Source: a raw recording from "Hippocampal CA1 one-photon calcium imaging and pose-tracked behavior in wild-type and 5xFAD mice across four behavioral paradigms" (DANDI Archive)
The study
201 miniscope sessions from 47 mice in open fields or a contextual fear task, collected for asking how CA1 cells represent place, movement, objects and context across days, genotypes and treatments (saline or the NMDA-receptor blocker MK-801).

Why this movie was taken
One recording of many, not chosen for its content. Wild-type male F36, 13 months, freely explores a round 98 cm arena on day 3 of 3, one day after MK-801 (0.3 mg/kg); no injection today. Dorsal CA1 is seen through a GRIN lens; GCaMP6s brightens as calcium rises in active neurons. Left: fluorescence, fixed contrast. Right: local dF/F above each pixel's 30th percentile, diffuse background removed, black 0 to white +42.2%; field-wide changes show only on the left. The 59.43 s clip starts 489 s into the session; 178 frames, each averaging 10 (about 0.34 s), so fast events are blurred. Pixels 2.42 µm; motion-corrected, lossy compression, possibly rotated or mirrored. Behaviour is not visible. Mean speed is about 8-13 cm/s at 6-18 s, mostly lower at 24-46 s, and 4-12 cm/s at 48-59 s. Rearing: 13.0-14.1, 14.8-17.1, 22.7-24.2, 28.4-29.7, 30.0-31.3, 37.3-38.2, 46.2-47.1 s. By the wall mostly 0-10.9 and 22.5-48.5 s; in the centre 51.7-52.3 and 53.1-59.4 s.

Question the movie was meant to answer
Where and when does calcium-reported activity change across the CA1 field during free exploration, and does it relate to speed, rearing or arena zone?

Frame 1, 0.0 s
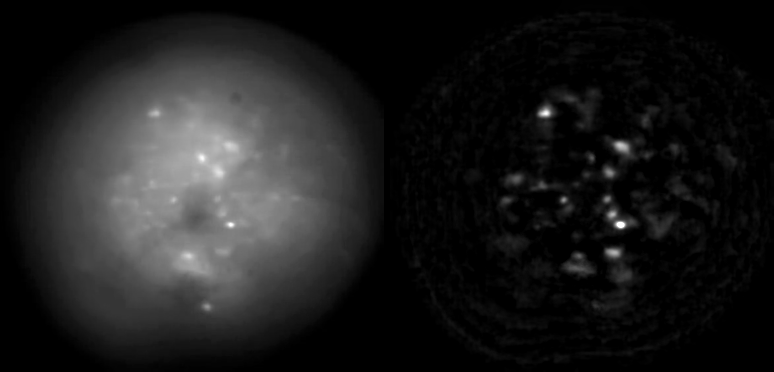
Dorsal CA1 is a thin sheet of pyramidal neurons that receives input from CA3 and entorhinal cortex, with local interneurons restraining their firing. In other work, many of these pyramidal cells are place cells: each is silent most of the time and fires bursts when the animal crosses its field, with theta rhythm pacing them during running. Spikes open voltage-gated calcium channels, and GCaMP6s reports the calcium rise, decaying over a second or more, so a glow outlasts the burst that caused it. The recording asks whether such activity follows speed, rearing or arena zone, one day after NMDA-receptor blockade, when most of the drug has probably cleared.

At this moment the mouse is by the wall, and CA1 is sparsely active: roughly ten compact, soma-sized sources stand above their own baselines, scattered among silent neighbours. One cell near the centre of the field is strongest, and another, well separated from it, is also high. A few somata glow in raw fluorescence but barely in dF/F, so they probably have high resting GCaMP signal rather than a current burst. The hazy patches are probably out-of-focus cells and neuropil. A single frame cannot say whether any transient is rising or decaying.

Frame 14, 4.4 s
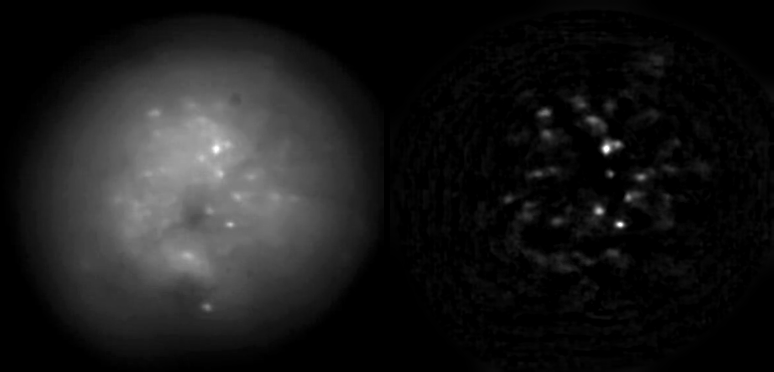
Several CA1 neurons fired nearly together just after the last note, and most of this interval is their calcium being cleared. By 0.7 s, a cell above the field centre, its neighbour just below and a small cluster nearer the centre had all brightened sharply. They then faded over the next three to four seconds, the first cell slowest and still clearly raised now. A fast rise and slow decay fit short spike bursts followed by calcium extrusion and GCaMP6s unbinding, so much of the present glow is probably residual.

The grouped onset could reflect shared place input or a brief synchronous population event; 0.34 s averaging cannot separate these, and scattered light may exaggerate apparent co-activity between touching cells. The mouse stayed by the wall without rearing, so neither explains the onset.

The strongest cell noted earlier remains high, probably through repeated firing, while the other is fading. Another neuron near the centre rises from about 3 s, as the active set changes.

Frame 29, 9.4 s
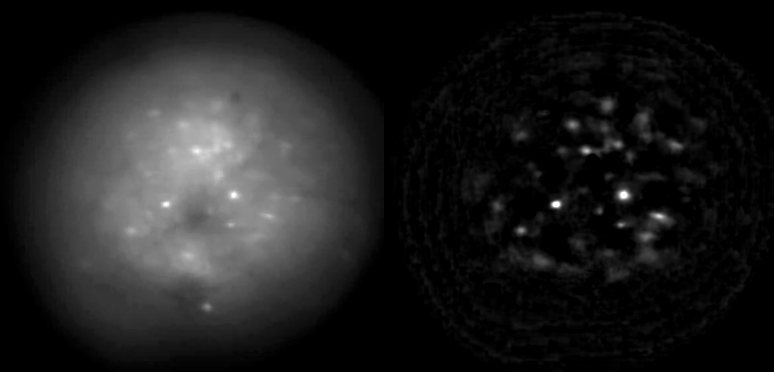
CA1 swaps one active set for another, as the mouse runs faster along the wall. The central neuron that began rising earlier peaks at about 5.4-6.0 s and has lost most of its signal by 9.4 s. The cluster above it keeps dimming, and the long-active strong cell finally declines too, so its drive has probably weakened.

Speed rose from about 6 s. A far-upper source and a broad lower-side patch brighten modestly at 6.7-7.1 s, and stronger recruitment follows from 8.4-8.7 s. Two well-separated somata flanking the centre rise steeply to become the brightest by 9.4 s, and several others join, including one above the centre and one toward the side. Their separation makes scattered light an unlikely cause of the shared timing. Raw fluorescence also brightens across the whole field, by about a sixth between 5.4 and 9.4 s, probably from neuropil and out-of-focus cells.

Running may therefore raise activity broadly, but older cells fell while others rose, so speed does not simply scale every cell. Entry into new place fields could select the cells, though position is not visible. No rearing occurred.

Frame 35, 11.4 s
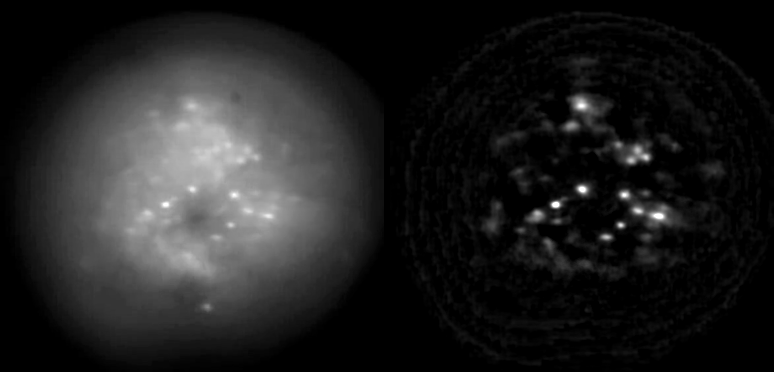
CA1 recruits a larger set of neurons in two closely spaced steps, around the time the mouse leaves the wall. Until 10.1 s the pattern barely changes. By 10.7 s, a cell between the two flanking somata, a broader source far above it and a small group to one side of the upper field have all brightened. By 11.4 s that group resolves into several adjacent somata, and more cells rise beside and below the centre. Meanwhile the flanking cell nearer that group fades while its counterpart stays high, so drive is being redistributed among cells, not scaled up uniformly.

The first step began before the wall zone ended at about 10.9 s, so crossing that boundary cannot have triggered it; approach to new place fields is a plausible cause. Running was already under way and rearing had not begun. Raw fluorescence also brightens diffusely, probably because neuropil and out-of-focus cells are active too, so overlapping light may inflate the clustered signals.

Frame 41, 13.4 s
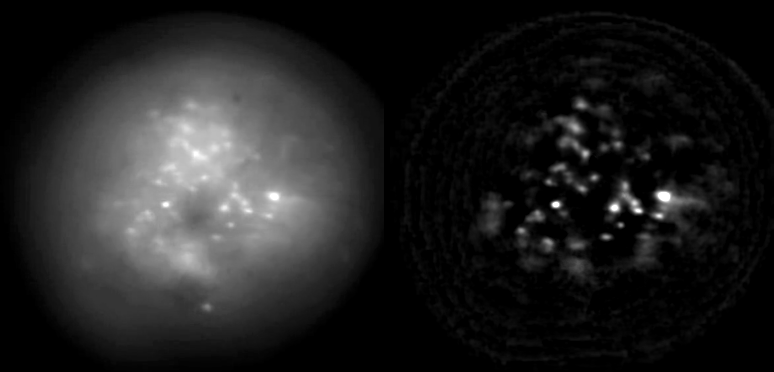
CA1 passes activity from one set of neurons to the next over about two seconds, as the mouse keeps running away from the wall. At 11.8-12.1 s adjacent somata beside the centre brighten into a short chain, while a cell across the centre and another above it also rise. From 12.4 s a side-field neuron surges and is the strongest source by 12.8-13.4 s; at 13.1 s a cell nearer the centre joins, then several dimmer somata above. Meanwhile the far upper source, its neighbouring group and a central cell decay, though the flanking cell noted earlier stays high, probably through continued spiking.

Staggered onsets fit successive place fields better than one synchronous population burst, although position is unseen. The side-field cell's steep rise begins about half a second before the scored rearing onset at 13.0 s, so the rear itself did not trigger it, though preparation to rear cannot be excluded. Recruitment of the wider set had begun over a second before. The haze beside that cell could be its processes, active neuropil or scattered light.

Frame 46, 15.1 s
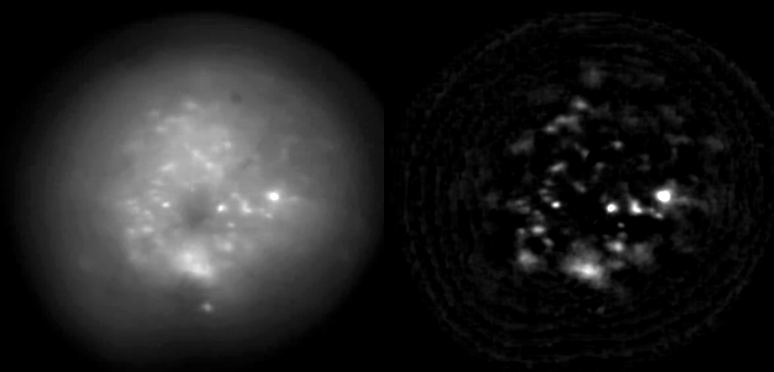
CA1 shifts its activity from the upper field to the lower field while the side-field neuron stays strongly active. The upper somata and surrounding diffuse fluorescence fade from 13.4 s, probably as spiking stops and calcium is cleared. A broad lower source instead ramps up from about 14.1 s, steepens by 14.8 s and has a bright core by 15.1 s; it is probably an out-of-focus cell or cluster with active neuropil. Smaller nearby sources also brighten at 15.1 s, as does one member of the chain beside the centre.

The side-field cell saturates the dF/F display, but its raw fluorescence dips slightly at 13.8 s and then climbs to 15.1 s, so it is still being driven. Its haze weakens while its soma brightens, so scattered somatic light alone is an unlikely explanation; neuropil or processes clearing calcium faster fit better.

The lower rise began before the second rear at 14.8 s, so rearing did not initiate it, though the late recruits could be related. The bright cell across the centre now dims after several seconds of activity.

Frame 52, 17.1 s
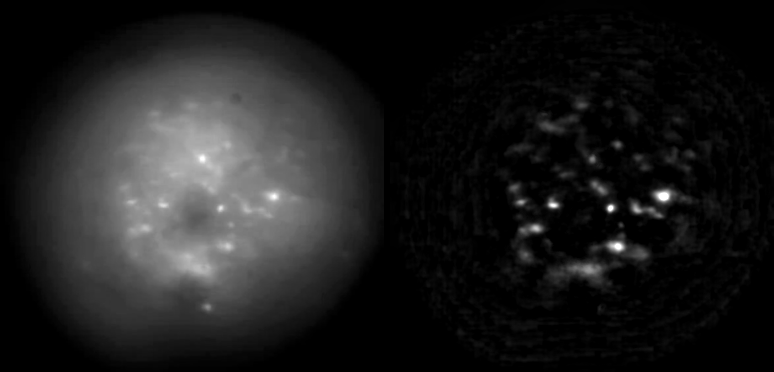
CA1 keeps exchanging active neurons during the single long rear (14.8-17.1 s), much of it in contact with the wall zone (15.2-16.8 s). The broad lower source peaks by about 15.4 s and then fades, probably as spiking weakens and calcium is cleared, while a more compact soma beside it climbs to a plateau by 16.1 s. Two adjacent side-field somata, opposite the saturated cell, brighten at 15.8-16.1 s and partly decay. A soma above the centre also rises, standing out in raw fluorescence but only modestly in dF/F, perhaps because its resting signal is high.

These opposing changes within one rear argue against a uniform rearing signal. Mean speed is still about 8-10 cm/s, so successive place fields remain possible, as are changes in head direction or view; position is unseen.

The cell across the centre keeps losing calcium, while a soma touching it brightens from about 16.1 s, so the two are driven separately. In raw fluorescence the saturated side-field cell reaches its highest level at about 15.8-16.5 s and only begins to fall by the end of the rear, whereas its neighbouring chain dims.

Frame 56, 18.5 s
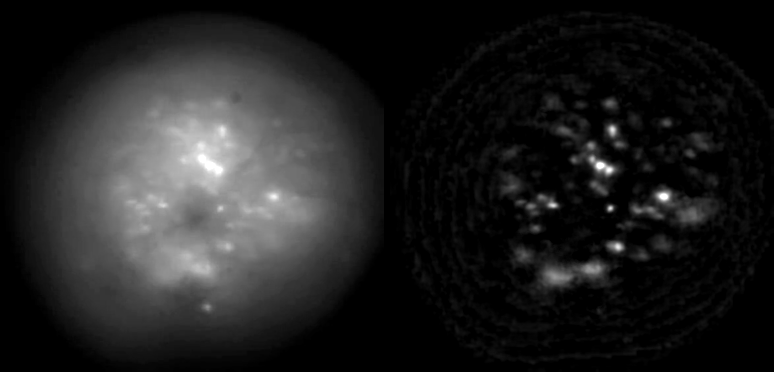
CA1 recruits a new upper-field group just after the long rear ends at 17.1 s, with the mouse off the wall again, while much of the earlier set loses calcium. An upper soma starts rising at 17.5 s and is bright by 17.8 s, when two touching somata above the centre also rise. That pair becomes the strongest of the new sources by 18.1 s, and a dimmer neighbour joins them by 18.5 s. The rapid onsets fit spike bursts, although light shared between touching cells may exaggerate their synchrony.

Broad patches also build more gradually beside the saturated cell and in the lower field, with matching diffuse raw brightening, probably from neuropil and out-of-focus cells. The compact lower soma, the small central cell and the adjacent side-field pair fade. The side-field cell fades too: although still near the dF/F limit, it loses about a quarter of its raw rise between 17.1 and 18.5 s, as expected if its spiking slowed around landing.

The broad lower source also began rising as the first rear ended, so landing or renewed movement could contribute, but two cases cannot establish this. New place fields or views remain alternatives.

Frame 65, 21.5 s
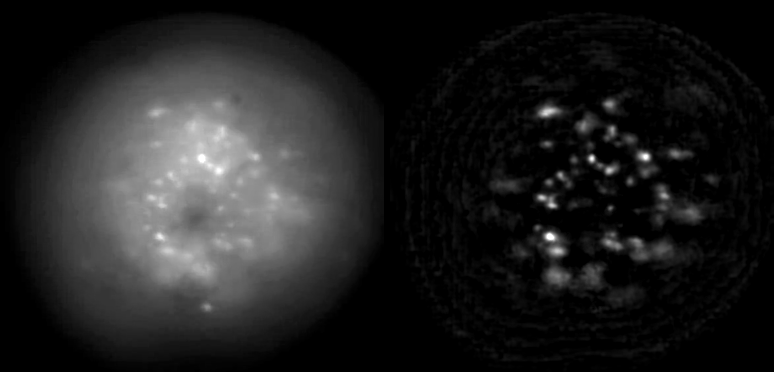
CA1 replaces its most persistent neuron with a new, widely scattered set. The side-field cell, strongly active since about 13 s, keeps losing signal, its raw rise falling by more than half between 18.5 and 21.5 s. The decline is gradual, fitting slow calcium clearance with little further spiking; dimmer sources touching it stand out as it fades. Above the centre, a third soma beside the bright pair surges by 18.8 s and outlasts them, so these neighbours do not share one time course.

At 18.8 s a soma in the upper side field starts rising. By 19.5 s it is bright, along with a far-upper source and two lower somata on the opposite side. Raw fluorescence across the field is now the brightest so far, but the separation of these compact sources argues against scattered light. Three of them stay high until about 20.8 s, fitting repeated spiking or slow GCaMP6s decay. Later, broad lower patches build by 20.8 s and another lower soma by 21.5 s.

No rear or wall entry occurs here, so neither is needed for such turnover. New place fields remain plausible, but position is unseen.

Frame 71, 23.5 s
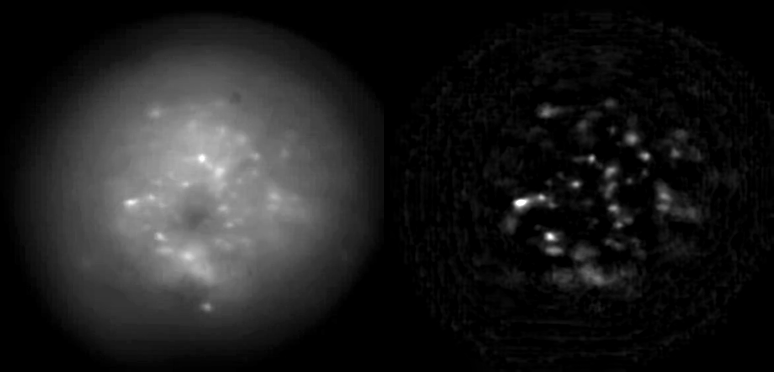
CA1 hands activity to a few new neurons as the mouse reaches the wall and rears, while much of the earlier scattered set loses calcium. Little changes until 22.2 s apart from gradual dimming. A small soma beside the centre then brightens at 22.5 s, peaks at 22.8 s and fades, fitting a short spike burst. A side-field source first appears at 22.8 s and is the brightest by 23.2-23.5 s. Its elongated signal joins a neighbouring soma that was already active, so it may include a process, overlapping cells or neuropil.

Near the centre, adjacent sources brighten at 23.2 s and partly fade, followed by a soma above them. The persistent lower neuron stays bright throughout, probably through continued spiking.

The first recruitment coincides with wall entry at about 22.5 s, and the side-field surge with rearing onset at 22.7 s. These events lie too close together to separate their influences, and the selective, staggered responses could equally reflect place or changing view.

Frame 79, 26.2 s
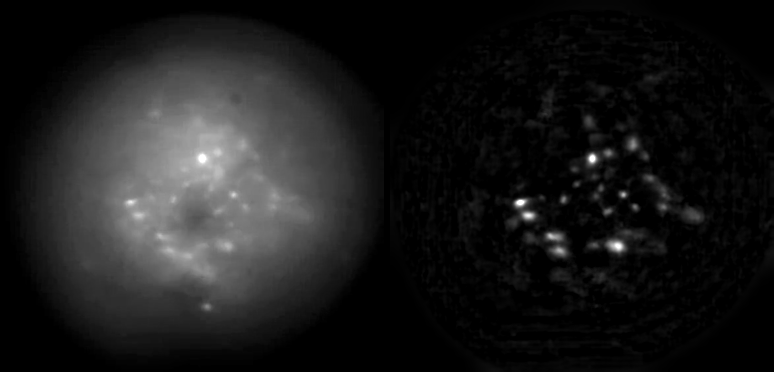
CA1 keeps recruiting selected neurons as the mouse ends its rear at 24.2 s and slows beside the wall, so sustained fast running is not needed for this turnover. An upper-field soma that began rising before landing surges to the display limit at 24.2 s, when a soma beside the centre also peaks; both then decay. Two small somata across the centre are bright by 24.5 s and fade slowly, fitting brief bursts followed by calcium clearance, while broad lower neuropil or out-of-focus cells dim.

The side-field soma stays bright through landing, so its activity is not confined to rearing. Its elongated extension fades, suggesting a separate neighbouring source, and a soma touching its other side strengthens from 24.8 s.

By 25.9-26.2 s, a lower soma and the raw-bright cell above the centre surge, well apart and over a second after landing. The latter now brightens in both raw fluorescence and dF/F, consistent with a real burst over a high resting signal. Local place, slow movement or changing view could drive this; awake-rest reactivation is possible but cannot be resolved at this frame rate.

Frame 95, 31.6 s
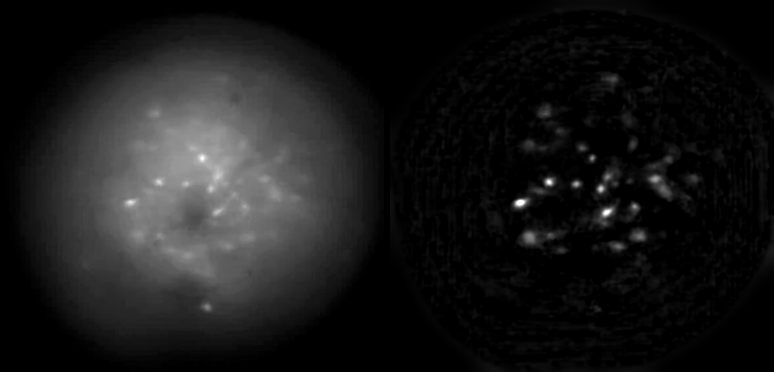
CA1 settles into a more stable active set while the mouse stays slow by the wall and rears twice (28.4-29.7 and 30.0-31.3 s). The raw-bright cell above the centre and the lower soma dim over several seconds, probably as spiking weakens and calcium is cleared. Of two touching side-field somata, one fades while the other strengthens, so they are driven separately.

A cluster near the centre and a broad lower source are already rising by 27.9 s, before the first rear. By 28.9 s the cluster is bright and two somata between it and the side field have joined. Most of this set persists into the second rear, so staying near one place could sustain it. Within the cluster, activity shifts at 30.6 s from one end toward the other, which fits overlapping cells better than a single process.

Turnover resumes before that second rear ends: by 30.9 s a soma below the cluster, another lower side-field source and an elongated source across the field brighten, and the cluster fades by 31.6 s. These recruits differ from those of the first rear, so rearing does not evoke one fixed response.

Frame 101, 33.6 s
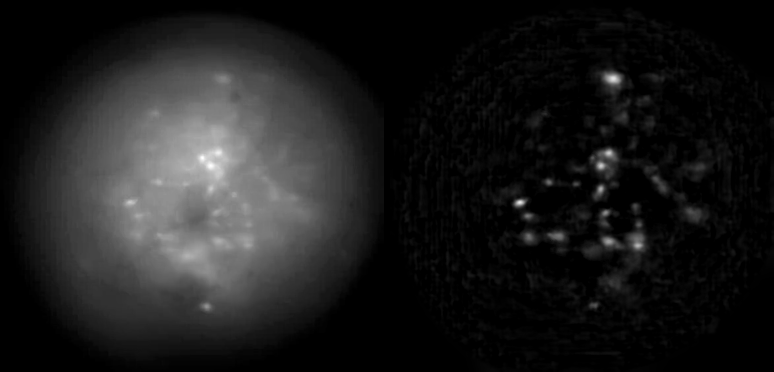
CA1 resumes rapid turnover beside the wall with no rear in progress, as the mouse's mean speed rises from about 2 to 7 cm/s after 32 s. An elongated source, across the field from the persistent side-field soma, already raised, brightens further at 31.9 s, peaks near 32.2 s and fades to a thin streak, probably overlapping somata or a process losing calcium.

At 32.6 s a far-upper source and a tight group above the centre rise together. By 33.2 s the group resolves into several bright spots beside the raw-bright cell, so it is probably adjacent somata. The distance to the far-upper source argues against scattered light, while raw fluorescence rises across the field, suggesting neuropil and out-of-focus cells joined in. Shared input or a brief population event could explain this timing.

Recruitment then reaches lower side-field neurons at 32.9-33.2 s and others below the centre at 33.6 s, as the soma below the earlier cluster fades. Neither rearing nor a zone change is needed. The brief movement bout makes locomotion, new place fields or head turns more likely than rest-related reactivation, though the 2 s speed averages cannot fix the order.

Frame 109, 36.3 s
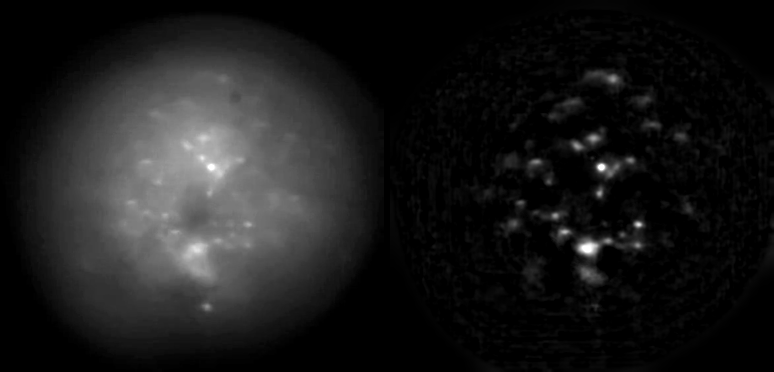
CA1 recruits another widely spread set of neurons while the mouse stays by the wall, not rearing, around the end of a brief movement bout (mean 7 cm/s to 34 s, then about 2). Two lower somata on one side brighten at 33.9 s. Between 33.9 and 34.6 s a broad lower-field source surges to become the strongest, along with faint upper sources far from it; a pair above the centre stands out by 34.9 s. That spread argues against scattered light and fits shared input or a brief population event, though successive place or view changes remain possible. The lower source brightens in raw fluorescence too, with a diffuse skirt, so it is probably a strongly active cell with neuropil or out-of-focus neighbours.

The tight group above the centre splits: one soma strengthens from 33.9 s and stays bright, probably through continued spiking, while its neighbour fades. This supports separate cells. A streak beside that soma sharpens by 35.9 s, perhaps a process or aligned cells.

The long-active side-field soma finally loses its calcium, although the mouse is still by the wall, so wall zone alone does not sustain it.

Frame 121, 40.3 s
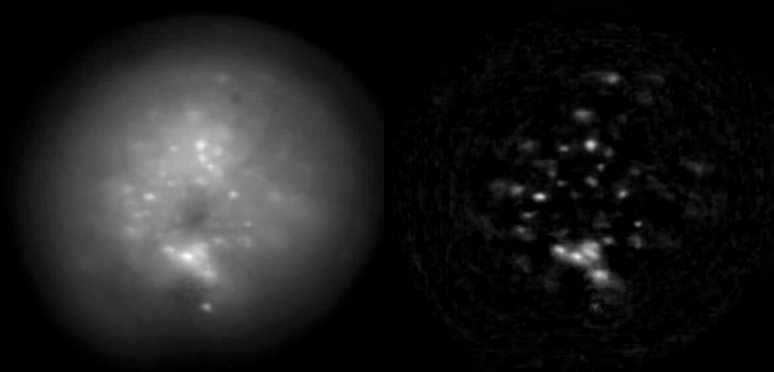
CA1 recruits two separate sets of neurons around a short rear (37.3-38.2 s), while the mouse stays by the wall. By 37.6 s, three somata that were quiet at 36.9 s are bright: one next to the long-active soma above the centre, one farther up and one toward the side. Two more upper somata stand out by 38.3 s. This first set starts close to rearing onset, but which came first is unresolved. The long-active soma and the broad lower source meanwhile fade, so rearing again brings redistribution rather than uniform gain.

The lower field then surges between 38.9 and 39.6 s, about a second after landing, which argues against tight locking to the landing itself. Its new peaks lie beside the earlier one, so this region probably holds several overlapping cells plus neuropil, driven at different times.

By 40.3 s one upper soma has strengthened while its neighbours dim, and the side soma stays bright, probably through continued spiking. Changing view, small displacements or a population event could drive the surge.

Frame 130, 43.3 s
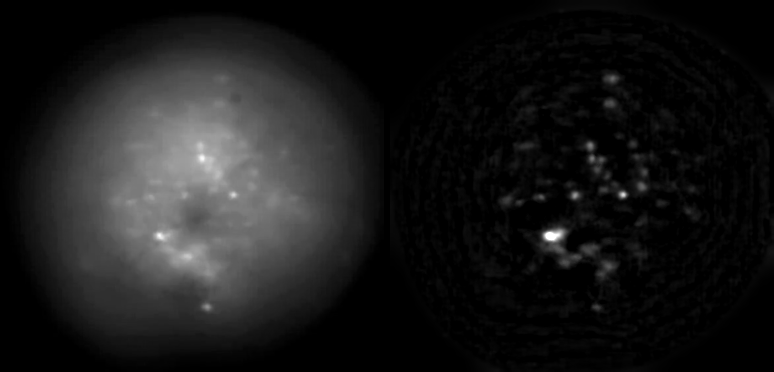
CA1 recruits two bursts of neurons beside the wall without rearing, the first at low speed (about 3 cm/s) and the second as mean speed rises to about 6 cm/s after 42 s, so neither a rear nor a zone change is needed. By 41.0 s a soma beside the centre has surged to near the display limit, together with a fainter elongated neighbour, and the pair above the centre strengthens. Another soma across the centre follows at 41.3 s. Diffuse side-field patches join them, probably neuropil and out-of-focus cells, and this spread fits shared input or a brief population event.

These cells then dim over about two seconds, as expected if spiking slows and calcium is cleared, while the lower-field group fades more gradually and the diffuse raw signal falls too.

As this set declines, a source at the edge of the lower group rises steeply by 43.0 s and dominates by 43.3 s, touching a dim lobe active since 41.0 s. A curved streak beside it at 42.3 s could be a process or active neuropil. Its late onset suggests separate drive, perhaps from this modest displacement or changing view.

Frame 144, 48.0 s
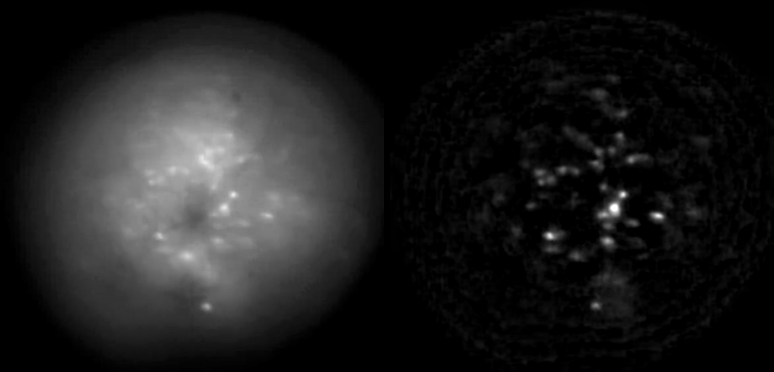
CA1 moves from its quietest phase so far, dominated by one persistent neuron, into renewed recruitment. The lower-group edge source saturates through 44.0 s, then fades slowly and is still clear at 48.0 s, probably through continued but weakening spiking, since a single burst should have cleared sooner. Around it the central somata dim. At 45.0 s a soma above it brightens with diffuse far-upper and side patches, probably neuropil or out-of-focus cells, then gradually fades.

An upper soma stands out by 46.3 s, close to rearing onset. The main surge starts at 46.7 s, within the rear (46.2-47.1 s): by 47.3 s a column of somata beside the centre, a side-field neuron and several upper cells are bright. After landing, recruitment still widens: one column soma dominates by 48.0 s, upper groups fill in, and raw fluorescence rises diffusely. Even so, the active set stays smaller than the sets seen during running at 12-24 s.

The timing lets rearing contribute, but earlier rears recruited other sets. The mouse is still by the wall, so leaving it is not the trigger; renewed movement, changing view or shared population input remain possible.

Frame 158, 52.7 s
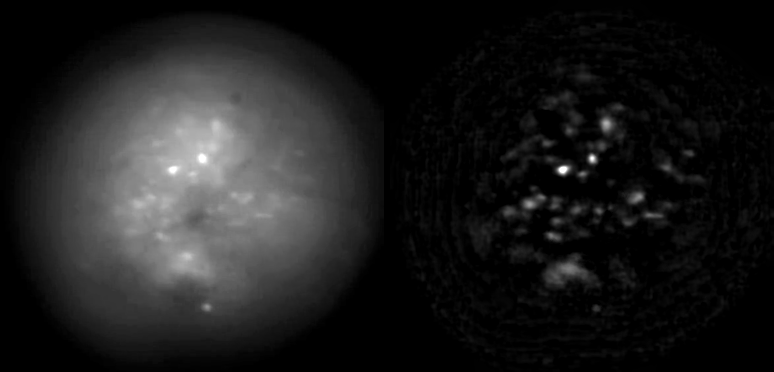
CA1 carries its renewed recruitment through the mouse's departure from the wall, then passes activity to new neurons as it crosses toward the centre. By 48.7 s two adjacent somata above the centre surge as diffuse raw fluorescence rises, probably from neuropil and out-of-focus cells. The column beside the centre then dims over about two seconds. Of the pair, one soma fades steadily to 50.4 s while its neighbour stays bright until then. At 50.7-51.0 s a third soma, about 13 µm from the fading one and at the site of the raw-bright cell seen earlier, surges and dominates at 52.0 s as the others wane. These separate positions and time courses fit independently driven neighbours.

In the lower field, one broad source fades as another builds gradually. A soma across the centre also rises at 51.4-52.0 s. By 52.7 s a soma beside the pair surges to become the strongest.

The pair's onset spans wall exit at about 48.5 s, but the wider surge preceded it. The 51.0 s recruitment likewise precedes centre entry at 51.7 s, so neither boundary started the turnover. Successive place fields are plausible as the mouse moves at 9-12 cm/s.

